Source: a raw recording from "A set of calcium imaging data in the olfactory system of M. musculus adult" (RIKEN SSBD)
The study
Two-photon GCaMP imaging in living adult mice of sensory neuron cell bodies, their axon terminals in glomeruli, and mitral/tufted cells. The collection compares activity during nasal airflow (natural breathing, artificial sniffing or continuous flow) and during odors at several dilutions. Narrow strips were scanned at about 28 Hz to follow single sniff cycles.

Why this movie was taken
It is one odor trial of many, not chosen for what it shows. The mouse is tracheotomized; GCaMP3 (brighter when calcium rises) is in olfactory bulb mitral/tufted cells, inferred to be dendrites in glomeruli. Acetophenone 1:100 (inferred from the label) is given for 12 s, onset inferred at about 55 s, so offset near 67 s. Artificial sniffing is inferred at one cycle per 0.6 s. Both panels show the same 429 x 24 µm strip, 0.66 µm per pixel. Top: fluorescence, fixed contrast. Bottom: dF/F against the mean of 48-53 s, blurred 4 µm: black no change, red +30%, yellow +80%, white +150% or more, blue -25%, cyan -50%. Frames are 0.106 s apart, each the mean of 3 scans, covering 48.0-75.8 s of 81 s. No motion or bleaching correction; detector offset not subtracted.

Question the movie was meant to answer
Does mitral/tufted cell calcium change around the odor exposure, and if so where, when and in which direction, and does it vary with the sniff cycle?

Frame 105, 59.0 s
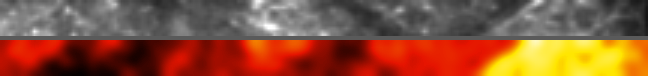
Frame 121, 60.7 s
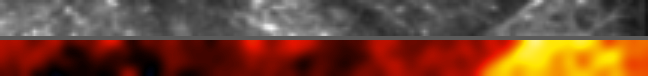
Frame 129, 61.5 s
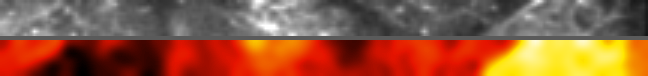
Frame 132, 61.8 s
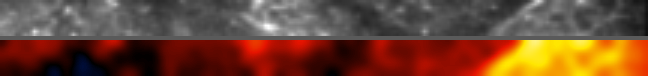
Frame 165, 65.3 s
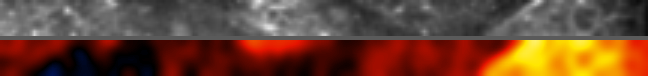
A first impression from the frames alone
The middle territory's odor decline looks subtractive: the floor sinks while the sniff swing is kept, as if the later undershoot were already building. Seen: middle crests and troughs go from about 61/36% (56 s) to 40/15% (60 s) to 27/6% (65 s). The cycle mean falls about 30 points, but the swing stays near 21-28 points. After odor the same territory settles about 18-20% below baseline. Inference: a slow negative component accumulates during odor and is exposed at offset, so 'faster adaptation' and 'undershoot' may be partly one process. Rough arithmetic agrees: the fall from 40 to 15% in 0.3 s needs a decay constant near 0.3 s if measured from zero, but about 0.5-0.6 s if the floor is near -20%, closer to the half second seen at the dim end after odor. Simple loss of sensory drive (receptor adaptation, presynaptic inhibition) should shrink the swing too. A slow focal shift could also subtract signal.

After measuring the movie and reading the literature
Odor response sinks while its sniff rhythm persists
In four trials at one site in a mouse's smell centre, the average calcium response above the after-odor level fell by about 25 to 55 percent during a 12-second odor while its rise and fall with each sniff shrank much less or not at all, and the dip after the odor did not match how far the response had sunk.

What could not be tested comes first: the cause. These movies have no inert fluorophore, drug, receptor-terminal recording or second field. Four trials repeat one site, so what follows describes one field.

When a smell is held for 12 seconds, mitral and tufted cell dendrites follow each artificial sniff on top of a raised calcium level. The reader saw the middle territory's level sink while its sniff swing was kept, and proposed that a negative signal builds up and is unmasked as the later undershoot.

The first half is right. In the main movie the middle's cycle mean falls from 45 to 18% while its swing goes only from 25.5 to 22.8. In four of four trials the loss is nearly even across the sniff, slope 0.10-0.14 where scaling would give about 0.38. Simulated gain loss and tonic loss are told apart by this analysis. It is not a middle trait: across five territories and four trials, swing is nearer kept than proportional in 19 of 20. Finer columns are less uniform, 85 of 114, and columns 120-162 show much gain loss. Weak and strong territories agree, so saturation is an unlikely common cause.

The second half, one process for decline and undershoot, is not supported as stated. Dim sinks 32-38 points but sits between -3 and +6% soon after odor; left sinks 9-10 and sits at -10 to -11%. Undershoot follows pre-odor sniff swing (r 0.86-0.93, four of four trials, beyond every shifted alignment) and not decline. After odor the swing is below pre-odor in 20 of 20 territory-trials. This suggests suppressed basal or airflow-driven activity. Against it, undershoot also follows brightness, and in gray units over all columns r is 0.52-0.73. A silent cell cannot dip, so inhibition may hide where basal activity is low.

Could processing have made this? Three-scan averaging damps the swing equally early and late, and the blur mixes neighbours; neither makes loss even across phase. Colour clipping affects dim in movie 4, where gray was used. Unsubtracted detector offset shrinks dF/F in dark columns and may inflate the undershoot correlation. A slow hemodynamic or out-of-focus signal could add to the decline.

My reading is that fading tonic excitation plus a persisting phasic response explains the odor period, with separate suppression afterwards. The nearest opened paper, PMC8059884, already separates tonic and inhalation-locked signals; PMC13066794 reports post-odor suppression. What I did not find in print is loss even across sniff phase, and an undershoot unrelated to that loss. The probable source paper (Iwata et al. 2017) could not be opened.

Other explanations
Accumulating inhibition exposed at offset (reader's idea), about 0.25: for, flat loss and a real undershoot of 11-16 points in the middle, whose own decay constant to that floor is 0.31-0.48 s. Against, undershoot does not scale with decline in any of 4 trials. Survives if capped by basal activity or if inhibition ends with the odor.
Pure multiplicative loss of drive, <0.05 for middle, left and dim; a real contributor in columns 120-162, where slopes reach 0.53 against 0.6 expected.
Indicator saturation masking gain loss, about 0.1 overall, about 0.25 for dim: strong saturation gives slope 0.09, but then the mean falls only to 0.77 against 0.46-0.74 here; weak left shows the effect too.
Dwindling odor supply would shrink the swing; not separately measured.
Focal shift or bleaching, <0.05 for the main effect: repeats 4 of 4, shifts <=0.25 px. Against me: in main, middle structure correlation drops to about 0.8 at 68-71 s and a local spot appears.
Hemodynamic or out-of-focus additive signal, about 0.2 as a contributor: weak gap columns also decline and undershoot and such a signal is additive by nature; it does not predict the loss of sniff swing after odor.
Common dF/F scaling from detector offset, about 0.2 as a contributor to the undershoot-swing correlation; it cannot explain why decline is unrelated.

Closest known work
Nearest, PMC8059884 (opened passages): glutamate and calcium at mitral/tufted tufts show inhalation-coupled and tonic components, adapting, facilitating and suppressive; calcium suppression nearly always mirrored in glutamate. Same: tonic and sniff-locked signals separable. Left as new: loss even across sniff phase within one response, and its lack of relation to the undershoot.
PMC13066794 (opened passages): ON-responding mouse glomeruli suppressed after odor, acetophenone included. Differs: here the strongest ON glomerulus is suppressed least.
PMC13116878 (opened passages): basal glomerular activity partly airflow-driven, permits graded decreases; no post-odor undershoot in passages read.
PMC8474650 (opened): output adapts more than receptor input over repeated 3 s pulses; amplitude, not sniff swing.
PMC4585128 (opened one passage; abstract): habituation after 30 s odor attributed to reduced peripheral input.
PMC6597857 (opened passages): prolonged excitation outlasts the inter-sniff interval and may shape tonic levels.
PMC4672005 (opened passages): spiking adapts after the first sniff.

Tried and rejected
Exponential fits: stable in the middle (T 4.0-5.5 s) but hit bounds for left and dim, unused there. Deconvolved sniff drive depends strongly on assumed tau (0.3-0.55 s); no claim rests on it. Colour-panel swing for dim in movie 4 rejected for clipping; gray used. Phase shifts wrapped by one cycle ignored. A first registration script failed, rerun in a check. The gray-based correlation 0.76-0.86 of a check left out the darkest columns; with them it is 0.52-0.73, so my first statement that gray gave a similar result was too strong.

